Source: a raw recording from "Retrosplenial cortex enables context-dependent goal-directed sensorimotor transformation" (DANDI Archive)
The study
Thirsty head-fixed mice learn to lick for water within 1 s of a brief single-whisker deflection, but only during one of two background noises, which alternate every 20 trials; licking after a tone is always rewarded. Left dorsal cortex is imaged through the cleared skull to ask how context changes cortical activity between sensation and movement.

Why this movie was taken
It is one of many recordings, from a control mouse (PB195, awake) carrying calcium-insensitive tdTomato (line inferred), so brightness reports blood, movement or stray light, not calcium. One panel shows dF/F minus each pixel's 25th percentile, from -2.1% (black) to +4.3% (white), without haemodynamic, motion or bleaching correction. Anterior is right, lateral up, midline along the bottom; the top right corner is outside the brain and can flicker. Fifteen raw frames (100 Hz) are averaged per frame, about 0.15 s each, for 29.85 s; single cells are not resolved. Pixels are 27.8 µm. Background is brown noise (whisker not rewarded). Whisker deflections at 2.9 and 13.9 s and a no-stimulus trial at 23.0 s, none with a lick response; other movements are not listed. Approximate atlas positions (x from left, y from top, %): whisker S1 (36,42), whisker M1/M2 (70,81), retrosplenial (43,90).

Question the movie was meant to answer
Without a calcium signal, does brightness change over the clip, where, and is any change related in time to the trials?

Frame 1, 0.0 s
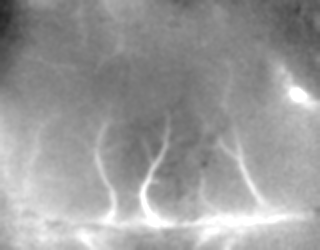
The dorsal cortex of an awake mouse is being viewed through cleared skull, with its neurons seen only as a blurred tdTomato glow beneath a pial vascular tree. Branching veins run medially and empty into the superior sagittal sinus along the midline. Because tdTomato does not sense calcium, spiking cannot change its brightness directly. Haemoglobin absorbs excitation and emitted light, so the glow should dim as blood volume rises and brighten as it falls; oxygenation and movement can also alter it. In such mice, arousal, movement and sensory input are known to change vessel calibre over about a second or more. The recording asks whether two unrewarded whisker deflections and a no-stimulus trial are followed by any such change.

At this moment, before any trial, the veins and sinus probably hold less light-absorbing blood than at their own low-brightness reference: they are the brightest structures, lit along their length rather than with paired bright and dark edges, which argues against simple sideways displacement. Most parenchyma sits modestly above reference, with central cortex lowest and medial and posterior cortex higher. The intense spot at the frontal margin could be a vessel or stray edge light. This is therefore a spontaneous vascular state, not a whisker response, and one frame cannot show its direction.

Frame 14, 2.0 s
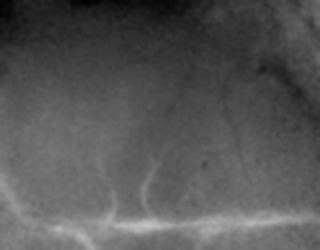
Blood is probably refilling the cortex, so haemoglobin absorbs more of the tdTomato glow. The parenchyma dims from about 0.3 s, but the bridging veins hold their contrast against it until about 0.8 s; the central vein then falls from about 1.3% above its surroundings to 0.2% by 2.0 s, without shifting sideways. The sinus fades last. That pace suits a change in vessel calibre and is too fast and uneven for bleaching. Lateral cortex darkens from the outset, its margin dropping below reference before 0.5 s, and medial cortex follows. One guess is that arterioles dilate in middle cerebral artery territory before the draining veins fill, though changing oxygenation, tissue tilt or fading edge light could contribute. By 2.0 s the anterior vein is faintly darker than its surroundings, while the posterior veins and sinus still stand out.

The frontal spot fades with the veins, but an oblique dark band replaces it between 1.8 and 2.0 s; that abrupt step looks more like movement or edge light than blood flow. All this precedes the 2.9 s deflection, so it is spontaneous.

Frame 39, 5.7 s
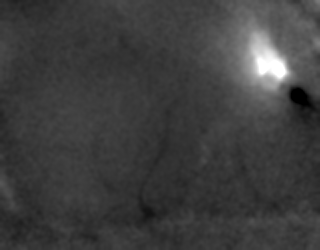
The cortex shows no response confined to whisker S1 after the 2.9 s deflection: S1 stays within about 0.1% of its surroundings while the whole field fluctuates, then drops into a dimmer state probably reflecting more blood, movement, or both. The anterior vein has already turned from dark to bright between 2.0 and 2.5 s, so the cortex was no longer simply refilling when the whisker moved. From 3.0 s the tissue darkens, most at its lateral and frontal margins, and has recovered by 3.6 s. That dip begins within about 0.2 s of the deflection, early for hyperaemia and not centred on S1. A stimulus-evoked twitch is possible, but a similar dip, with a dark frontal margin, occurred at 2.1 s without any stimulus.

The bridging veins stand out brightly along their length by 4.5 s and fade at 5.1 s. Within the next half second the parenchyma falls by nearly 1%, and by 5.5 s all three are darker than their surroundings. Vessels refilling during arousal would fit the reversal in place, but tissue and veins fall together unusually fast for blood. The frontal margin blacks out as the drop begins at 5.25 s, and a bright patch grows beside it from 5.4 s, saturating by 5.7 s. The mouse is therefore probably moving before and during the darkening, and changed light may supply part of it.

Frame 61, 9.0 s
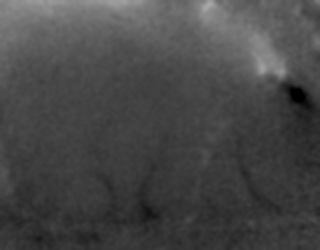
The cortex goes through another spontaneous cycle, probably emptying of blood briefly and then refilling, with no trial to drive it: the last deflection was about 3 s before this interval began. The anterior bridging vein brightens first, faintly at 6.2 to 6.3 s. By 6.8 s the parenchyma, all the bridging veins and the sinus are bright, so absorption by haemoglobin has probably dropped. The reversal is slower: the veins fade unevenly, the central one outlasting the others at 8.0 s, and by 9.0 s their medial segments are dark and the sinus no longer stands out. They reverse contrast in place, favouring changed blood volume, oxygenation or light over sideways displacement.

The half-second brightening seems fast for arteriolar constriction alone. A movement-related fall in venous volume is one guess; in other awake mice the large draining veins lose haemoglobin at the onset of running (PMC11931294).

The lateral margin does not simply follow the rest. It brightens from 7.5 to 7.9 s while medial cortex dims, fades by 8.7 s and brightens again abruptly at 9.0 s, when a frontal bright patch appears beside a dark one. The frontal dark patch itself swells and shrinks several times. Blood volume alone explains this poorly; tilt or edge light, from small repeated movements, probably contributes.

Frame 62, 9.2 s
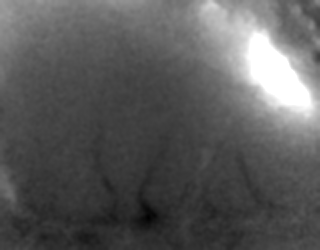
The mouse probably moves here, letting stray light in at the frontal edge, while its cortical veins stay in the blood-rich state reached by 9.0 s. Within one 0.15 s step, the frontal margin goes from modestly bright to saturated, and the flare swallows the dark patch beside it. No vessel would be expected to empty that fast, and tdTomato cannot report a burst of spiking. The glow fades gradually into the neighbouring frontal cortex, as scattered light would. A facial or forelimb movement is one guess, but no movement record confirms it.

The bridging veins keep their positions, so any brain shift is small. The posterior vein stands out darker over a longer stretch, and the central vein's junction with the sinus darkens slightly, consistent with continued filling. The nearest deflection was over 6 s earlier, so this is not trial-related. My first suggestion that the frontal spot might be a vessel now looks unlikely.

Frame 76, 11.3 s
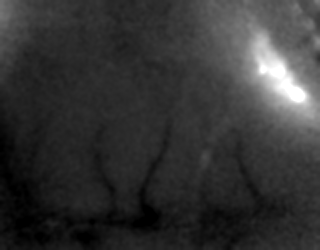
The cortex briefly looks poorer in absorbing blood, then probably refills more deeply than before, again with no trial near it. The parenchyma lightens and the bridging veins lose much of their dark contrast as early as 9.3 s, under the frontal flare, and by 9.9 s only the central vein's junction still stands out. From 10.1 s the veins darken again in place. By 11.3 s the central vein is dark far out into the cortex, the sinus is dark in stretches, and the parenchyma is at its dimmest of this interval, about 1% below reference and lower posteriorly.

The frontal flare has subsided by 9.9 s, returns abruptly at 10.7 to 10.8 s and is shrinking by 11.3 s, probably marking a second movement. Losing stray light darkens dim veins most, so the waning flares may add to the darkening on either side of the second one. The veins nevertheless stay dark while that flare is at its peak, so frontal light does not account for everything. In other awake mice, running dilates cortical arterioles with an onset near 0.6 s (PMC7556878); the first movement may have driven this filling, though venous pressure or oxygenation could contribute.

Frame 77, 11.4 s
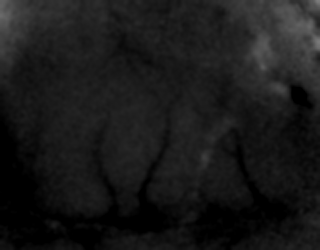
The frontal flare collapses within one 0.15 s step as the veins reach their deepest dark contrast so far, probably because the mouse moves again while its cortex is still filling with blood. The brightest part of the flare turns into a sharp dark patch at the same site. Neither blood flow nor tdTomato would reverse that fast, which strengthens the case for movement or edge light.

The parenchyma also dims abruptly, even in posterior cortex. Loss of scattered flare light may explain part of this near the frontal margin, and a small tilt could add to it. The bridging veins, however, darken in place: the anterior and posterior ones deepen, a faint lateral branch emerges, and the sinus becomes an almost continuous dark band. This pattern fits more haemoglobin in the draining vessels, though the sinus now sits at the display floor, hiding further filling. The next deflection is 2.5 s away, so this state is spontaneous.

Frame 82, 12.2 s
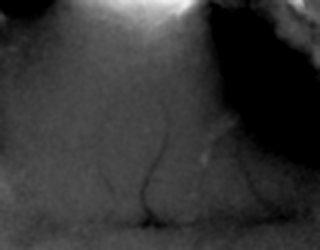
The mouse probably makes its largest movement so far, perhaps raising a forelimb toward its face, and shadows its own frontal cortex. From 11.6 s, dark patches there merge within about 0.15 s into a region spanning vascular territories. By 11.8 s it has a steep edge and hides the anterior vein; by 12.0 s a saturated glare lights the lateral margin. Blocked and reflected light fit this better than blood flow or spreading depolarisation, though tilt is possible and no movement record confirms a limb.

The tissue is at its dimmest around 11.6 s, when much of medial cortex lies below the display range. The central vein is still strongly dark at 12.0 s; by 12.2 s it is thinner, the posterior one is nearly gone and the sinus is reduced to a narrow band, while the parenchyma rises by nearly 1% in one 0.15 s step. A movement-related fall in venous volume is one guess. However, equal added light gives dim veins the larger fractional rise, so the lateral glare could erase much of their dark contrast by itself, and the rise is very fast for blood. Venous emptying is therefore uncertain. A vessel between the central and anterior veins does the opposite and looks bright throughout. The anterior vein re-emerges in place, so any lasting shift is small. The next deflection is still 1.7 s away.

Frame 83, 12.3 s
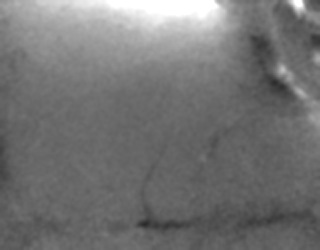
The mouse probably withdraws whatever was shading its frontal cortex, perhaps a forelimb. Within one 0.15 s step, the blacked-out region returns close to the brightness of its neighbours, leaving only a thin dark strip beside a bright rim at the frontal margin. Tissue could not clear that much blood, or recover from spreading depolarisation, so quickly, which strengthens the case for blocked light. Lateral glare widens at the same moment, so the movement is probably still under way.

The bridging veins continue to lose dark contrast: the central one is fainter and the posterior and anterior ones are nearly lost. The sinus does not follow, staying sharply dark from the central junction forward. Falling volume in the bridging veins ahead of the sinus would fit, but the parenchyma rises by about 1% everywhere in the same step, and scattered glare probably supplies much of that. The vessel between the central and anterior veins flips from bright to dark, opposite to its draining neighbours. It is not behaving as another draining vein, and no artery would be expected to dilate so fast, so changed light or slight displacement is likelier. The next deflection is still 1.6 s away.

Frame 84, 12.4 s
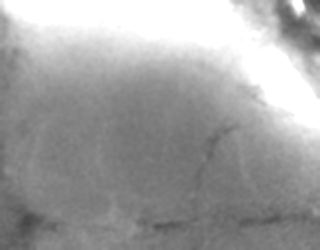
The mouse probably keeps moving and throws far more stray light onto its cortex, perhaps from a limb or the face; no movement record identifies the source. Within one 0.15 s step, glare saturates the lateral margin and swallows the dark frontal strip, then grades inward so that central cortex brightens least. Neither blood draining from the tissue nor tdTomato would produce that speed and gradient.

The bridging veins lose their dark contrast together: the central one almost vanishes, while the posterior and anterior ones are already faintly bright. The sinus lags, with dark segments persisting. Because equal added light gives dim veins the larger fractional rise, this reversal cannot be read as venous emptying while the glare is so strong. The vessel between the central and anterior veins does the reverse, darkening along its length from the anterior vein toward the midline as the tissue around it brightens. Slight displacement or tilt could contribute there, as the new dark patch at the posterior midline may also suggest. The next deflection is still 1.5 s away.

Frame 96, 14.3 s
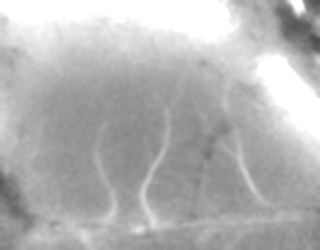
The draining veins now probably do lose absorbing blood, well before the 13.9 s deflection. All three main bridging veins are brighter than their surroundings by 12.8 s, when strong glare could account for it. But the frontal glare retreats abruptly at 13.2 s, and from then until 14.3 s the central and anterior veins roughly double their contrast in place, from about 0.4 to 0.8%, under broadly similar glare. The posterior vein gains little until 14.1 s. The sinus lags, losing its dark segments by 13.7 s and becoming a bright band by 14.3 s. Lower venous volume after movement, or better-oxygenated blood, would fit.

The vessel between the central and anterior veins stays patchily dark. It may be an artery still dilated as veins empty, but its contrast deepened within a few tenths of a second as the tissue brightened, faster than an artery should dilate; changed light or slight displacement may matter more.

Whisker S1 stays within 0.03% of its earlier level relative to its surroundings in the 0.4 s after the deflection, so it shows no distinct change. The brief, modest widening of the frontal flare at 14.0 to 14.1 s could be an evoked twitch, but similar changes occurred without stimuli.

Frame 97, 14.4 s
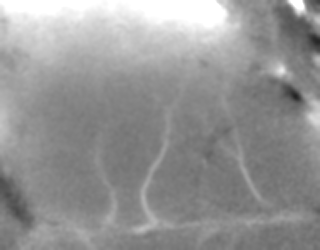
The mouse probably moves again, removing the light at its frontal edge while its draining veins keep less absorbing blood than at reference. Within one 0.15 s step, the saturated frontal flare collapses to a bright spot beside a dark patch, and the cortex as a whole dims by about 0.5%. That is too fast for blood flow and repeats the pattern at 11.4 s.

The collapse partly tests the venous reading. The central and medial anterior veins and the sinus remain brighter than their surroundings, so frontal glare alone did not create their contrast. However, the central vein's contrast falls by about a fifth and the lateral stretches of the posterior and anterior veins fade, so stray light probably contributed, and lateral glare persists.

The patchily dark vessel between the central and anterior veins becomes thinner and fainter in the same step. An artery would hardly narrow this fast, which weakens my dilated-artery guess; its contrast seems to follow the light reaching the tissue, though slight displacement is possible.

About 0.5 s after the deflection, whisker S1 dims only with its neighbours, showing no local response.

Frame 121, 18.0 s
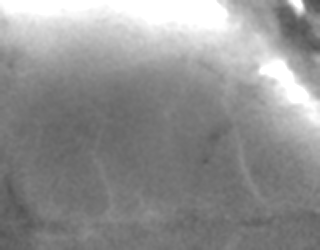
The cortex probably refills with blood from the start of this interval until about 16 s, stays full until 17.4 s, then begins to lose blood again. The parenchyma falls steeply to 15.0 s and levels off by 15.9 s, having dropped about 1.5% since shortly after the deflection. The bridging veins fade in place with it: the anterior one is lost by about 15.5 s and the central one by about 16 s, while a bright stretch of sinus near its junction lasts to 15.6 s. The sinus goes on darkening until 17.4 s, and the central vein's medial end is then faintly dark. The frontal flare widens and narrows meanwhile, so it does not explain the sustained fall, though falling oxygenation and waning lateral light could contribute. By 18.0 s the parenchyma and the anterior and posterior veins have brightened, while the sinus lags.

This fall begins about 0.4 s after the 13.9 s deflection, early but possible for a haemodynamic response. However, it starts together with an abrupt change in frontal light, spreads far beyond whisker S1 and resembles the untriggered cycle ending at 9.0 s. Movement or arousal is at least as likely a driver. The posterior midline margin flips from dark to bright and back, suggesting slight tilt as well.

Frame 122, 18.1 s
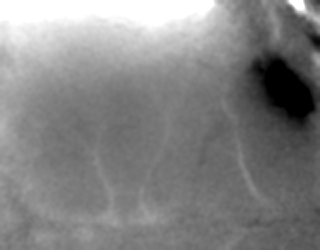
The mouse probably moves abruptly, shading the frontal margin, while its draining veins continue the loss of absorbing blood that began by 18.0 s. Within one 0.15 s step, the saturated frontal flare becomes a black patch with a soft surround. This is the flip seen at 11.4 s but larger, and too fast for tissue to fill with blood or for spreading depolarisation.

The central vein reappears along its length, the anterior and posterior veins brighten in place, and the sinus brightens around the central and posterior junctions. The anterior vein gains contrast even as nearby frontal light is lost, so frontal glare did not create it. Lateral glare spreads inward posteriorly, however, and may lift the posterior vein. A movement-related drop in venous volume is one guess, but the posterior midline shadow vanishes and the patchy dark vessel fades in the same step, so slight tilt probably contributes.

The last deflection was over 4 s ago, and whisker S1 shows no distinct change.

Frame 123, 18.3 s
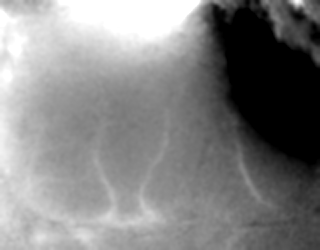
The mouse probably brings something, perhaps a forelimb, further across its frontal cortex while its draining veins stay relatively poor in absorbing blood. Within one 0.15 s step, the frontal shadow expands about sixfold, hides the lateral stretch of the anterior vein and ends at a smooth curved edge that ignores vascular territories. Spreading depolarisation advances at only 2 to 9 mm per minute (PMC5602748), far too slowly for this, and blood could not fill the area so evenly. The event resembles the one at about 12 s, suggesting a repeated movement, though no record identifies a limb.

The central and posterior veins brighten in place, and the sinus becomes a continuous bright band between their junctions. Continued venous emptying would fit, but new glare saturates the posterior margin, and central and posterior parenchyma lightens with the veins. The medial anterior vein, nearer the shadow, hardly brightens; it stands out more mainly because its surroundings darken. Added light, with its larger fractional effect on dim veins, probably supplies much of the posterior rise. The last deflection was over 4 s ago.

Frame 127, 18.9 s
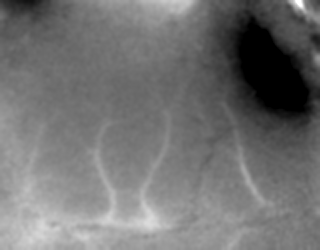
The cortex's draining veins stay relatively poor in absorbing blood, or better oxygenated, while the mouse probably withdraws whatever was shading it. The frontal shadow holds until 18.8 s, then shrinks within one 0.15 s step to an oval patch, uncovering the lateral anterior vein. The lateral glare, already receding, collapses in that step; the posterior glare peaks at 18.5 s and fades more gradually. Tissue clearing blood could hardly produce so abrupt a retreat.

The bridging veins remain bright in place as the glare falls. The anterior vein stands out more than at 18.3 s, the posterior one shows its lateral arch, and another vein emerges farther back. Added light therefore explains less of the venous brightening than I suggested at 18.3 s, although the sinus junctions dim from their 18.5 s peak and probably owed some brightness to it.

The patchy dark vessel returns as the shadow retreats. An artery would hardly dilate in that step, so its contrast again seems tied to the light over frontal cortex, or to slight displacement. The last deflection was 5 s ago, so nothing here is clearly trial-related.

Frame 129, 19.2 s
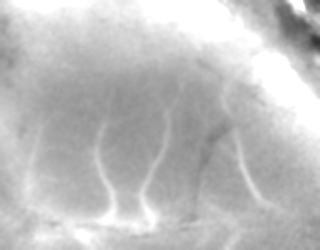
The mouse probably finishes withdrawing whatever shaded its frontal cortex, then scatters light onto it, while its draining veins stay bright. By 19.1 s the frontal shadow has broken into two small dark patches beside a bright spot. One 0.15 s step later, saturated glare covers that site and the lateral margin, grading inward so that central cortex brightens least. Neither blood flow nor tdTomato would reverse this way, and the sequence echoes 12.2 to 12.4 s.

The bridging veins and sinus junctions brighten in place, but added light lifts dim vessels most, so further venous emptying cannot be inferred.

The patchy dark vessel does the opposite, becoming broader, darker and continuous from the anterior vein to the sinus. It interrupts the vein where they meet, as an overlying artery might. Dilation is possible, but its contrast has repeatedly changed in step with abrupt changes in tissue brightness and frontal light, so an optical effect of posture, from scattered light or slight displacement, remains likelier. The last deflection was over 5 s ago.

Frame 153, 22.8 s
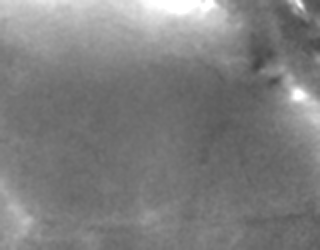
The cortex probably refills with blood from about 21 to 22.8 s, just before the no-stimulus trial at 23.0 s. The bridging veins dip at 19.8 s, and the central and anterior ones are bright again by 20.4 s. The sinus lags, becoming a bright band only by 21.3 s. After 21.0 s the veins fade in place: the anterior one is faintly dark from 22.2 to 22.7 s, the central one outlasts it, and by 22.8 s all have merged into dimmer parenchyma. The frontal flare is broader at 21.6 and 22.2 s than at 21.0 s, so waning frontal light cannot explain the early fading; falling oxygenation could contribute.

No deflection came within 7 s, so this untriggered cycle further weakens a stimulus explanation for the refilling after the 13.9 s deflection.

Between 22.2 and 22.8 s the flare collapses to a spot beside dark patches, probably another movement. The patchy dark vessel has been fading gradually as the tissue dims, even while the flare was broad, so frontal light alone does not set its contrast. The cortex is dim and still changing as the trial approaches.

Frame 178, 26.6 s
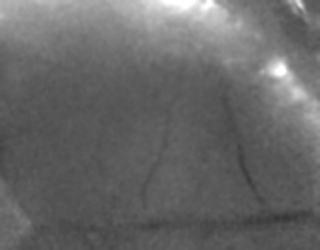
The cortex probably loses some absorbing blood, then refills strongly, after a trial in which no whisker was deflected. The anterior vein brightens first, by 23.4 s while the frontal margin is dark, so frontal glare did not create its contrast; the central and posterior veins barely stand out before 24.3 s, and the sinus is still dark then. All three bridging veins are bright by 24.6 s and remain so at 25.4 s. By 25.9 s they have vanished into the dimmest parenchyma of this interval, and by 26.6 s the anterior and central veins and sinus are dark in place. The parenchyma is halfway through its fall at about 25.4 s, the anterior and central veins about 0.3 s later and the sinus later still, suggesting that arterioles and capillaries fill ahead of drainage. The frontal flare is broader at 25.9 than 25.4 s, so waning frontal light cannot explain the drop, though fading lateral and posterior edge light may add to it.

A stimulus is therefore unnecessary for such a swing; arousal or movement is likelier.

The patchy dark vessel persists as frontal light flips, then disappears with the bright veins as the tissue dims, so my displacement explanation looks less secure.

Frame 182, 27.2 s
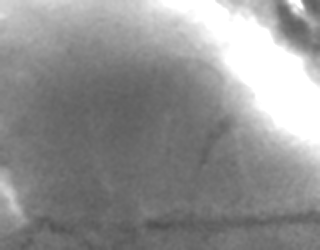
The mouse probably moves again, and its draining veins lose their dark contrast within about half a second. The frontal flare grows from a spot to a saturated band, with its largest jump between 26.9 and 27.0 s, while lateral and posterior edge light also increases. The central and anterior veins are still dark at 26.9 s, mostly lost at 27.0 s and faintly bright by 27.2 s. Because scattered light lifts dim vessels most, it could account for much of this, along with the parenchymal brightening, which is weakest around central cortex and whisker S1. Lower venous volume may contribute, but the sinus stays dark anterior to the central junction, so drainage has not cleared everywhere.

The patchy dark vessel starts to reappear by 26.9 s, before the veins fade, and is clear by 27.0 s. An artery would rarely dilate so quickly, so the changing frontal light, or slight displacement, is the likelier cause; the shifting posterior midline shadow also suggests tilt. The last deflection was 13 s ago, so this change is spontaneous.

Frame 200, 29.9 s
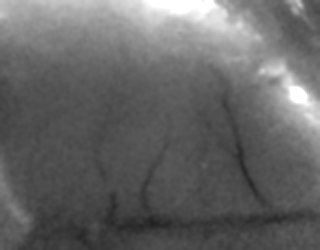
The cortex goes through one more untriggered cycle, its draining veins losing absorbing blood, or becoming better oxygenated, before the tissue refills. From 27.2 to 27.6 s the bridging veins and parenchyma brighten although the frontal flare shrinks, so scattered frontal light explains less of the venous brightening than I suggested; lateral glare grows meanwhile and may contribute. The sinus lags, becoming a bright band by 28.5 s. The parenchyma then dims by more than 1% within about 0.8 s and the veins have almost vanished by 28.9 s, turn dark by 29.4 s and deepen with the sinus by 29.9 s. Frontal light is nearly steady from 28.5 s. The tissue is halfway through its fall at about 28.5 s, the central and anterior veins at 29.0 s and the sinus near 29.3 s, as arteriolar and capillary filling ahead of drainage would predict. Lateral and posterior edge light fades with the tissue and may add to its drop, but not to the later venous darkening.

The patchy dark vessel disappears with the dimming tissue, under steady frontal light, weakening an explanation from frontal glare or posture. A dilated artery that narrows is again possible, but it would have to change in exact step with the tissue.

Across the clip, calcium-insensitive brightness swings through vessels and parenchyma, by about 3.6% from lowest to highest in central and posterior cortex, without consistent timing to the trials.

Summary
In this awake mouse, tdTomato gives cortical neurons a calcium-insensitive glow. Haemoglobin absorbs excitation and emitted light, so the glow should fall as vessels fill and rise as they empty or, depending on wavelength, as oxygenation changes. The bridging veins repeatedly reversed contrast in place: bright at 0.0 s, about 6.8 s, 14.3 s, 18.9 to 21.3 s, 24.6 to 25.4 s and 27.6 to 28.4 s; dark at 5.5 to 5.9 s, 9.0 s, 10.7 to 12.0 s, 26.6 s and 29.9 s, with weaker darkening near 17 s. The parenchyma broadly followed, and the sagittal sinus lagged it by about 0.6 to 1 s. Probably much of the cortex filled and emptied over seconds, driven by arousal, movement or spontaneous vasomotion, although oxygenation could contribute.

Not all of this is blood. Tissue and veins also changed together between single 0.15 s frames, faster than vessels should, so a shared change in light contributes. The frontal and lateral margins flared or blacked out within 0.15 s, notably at 11.4, 12.0 to 12.4 and 18.1 to 19.2 s, most likely because movement shaded the cortex or scattered light onto it. Across the clip, vein contrast followed this edge light only weakly, but venous emptying is least certain while the glare was strong.

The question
Partly answered. Brightness clearly changes without a calcium signal: by about 3.6% from lowest to highest in parenchyma, by up to about 1% more along the veins, and most violently at the frontal and lateral edges (compare 0.0, 11.3, 14.3, 18.9 and 29.9 s). No change is consistently related to the trials. Whisker S1 stayed within about 0.1% of its surroundings after both deflections (3.0 to 3.9 s, 14.0 to 14.4 s); the same measure in a calcium-reporting mouse of this dataset gave about 0.8 to 1.2% in the first frame after each deflection, above strong spontaneous activity. Earlier work with tdTomato mice also found no clear whisker-evoked response (PMC8285666). Beginning about 0.4 s after the 13.9 s deflection, the whole field fell by about 1.5% over some 2 s. That is one of the larger falls in the clip, but it began with an abrupt change in frontal light, did not follow the first deflection, and resembles cycles ending at 9.0, 22.8 and 29.9 s without a stimulus and one after the no-stimulus trial (26.6 s). Two deflections cannot exclude a small or variable evoked response, and blood, oxygenation and movement remain unseparated.

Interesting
1. One vessel beside the anterior vein is dark when veins are bright (14.3, 19.2 s) and bright when they are dark (5.5, 11.6 s). Its contrast mirrors parenchymal brightness almost exactly and without delay (correlation about -0.94 here, -0.85 in another recording of this mouse). An artery changing opposite to the veins is possible, but the match holds between single frames, and the absence of paired bright and dark edges argues against simple displacement; an optical property of this vessel is a third option. Confidence in an arterial volume change is low. Test: identify it by two-photon angiography and measure its diameter alongside fluorescence at two wavelengths.

2. The sinus follows the parenchyma by 0.6 to 1 s, and in two late cycles the bridging veins darkened 0.3 to 0.5 s after the tissue (25.9 then 26.6 s; 28.9 then 29.4 s). Blood changes may pass from arterioles and capillaries to drainage. Confidence is moderate for the sinus, since stray light would not lag, and low for the bridging veins, which fell with or before the tissue at 5.2 and 21 to 22 s. Test: cross-correlate full-rate traces by vessel class, with two-wavelength reflectance to separate volume from oxygenation.

3. The veins do not change equally: the anterior one brightens alone at 23.4 to 24.0 s and is darkest of the three at 26.4 and 29.9 s, although all were similarly dark at 11.3 s. Their drainage territories may fill semi-independently. Confidence is low to moderate, given uneven stray light. Test: compare veins over many cycles alongside pupil, face and limb video, with the edge light masked.

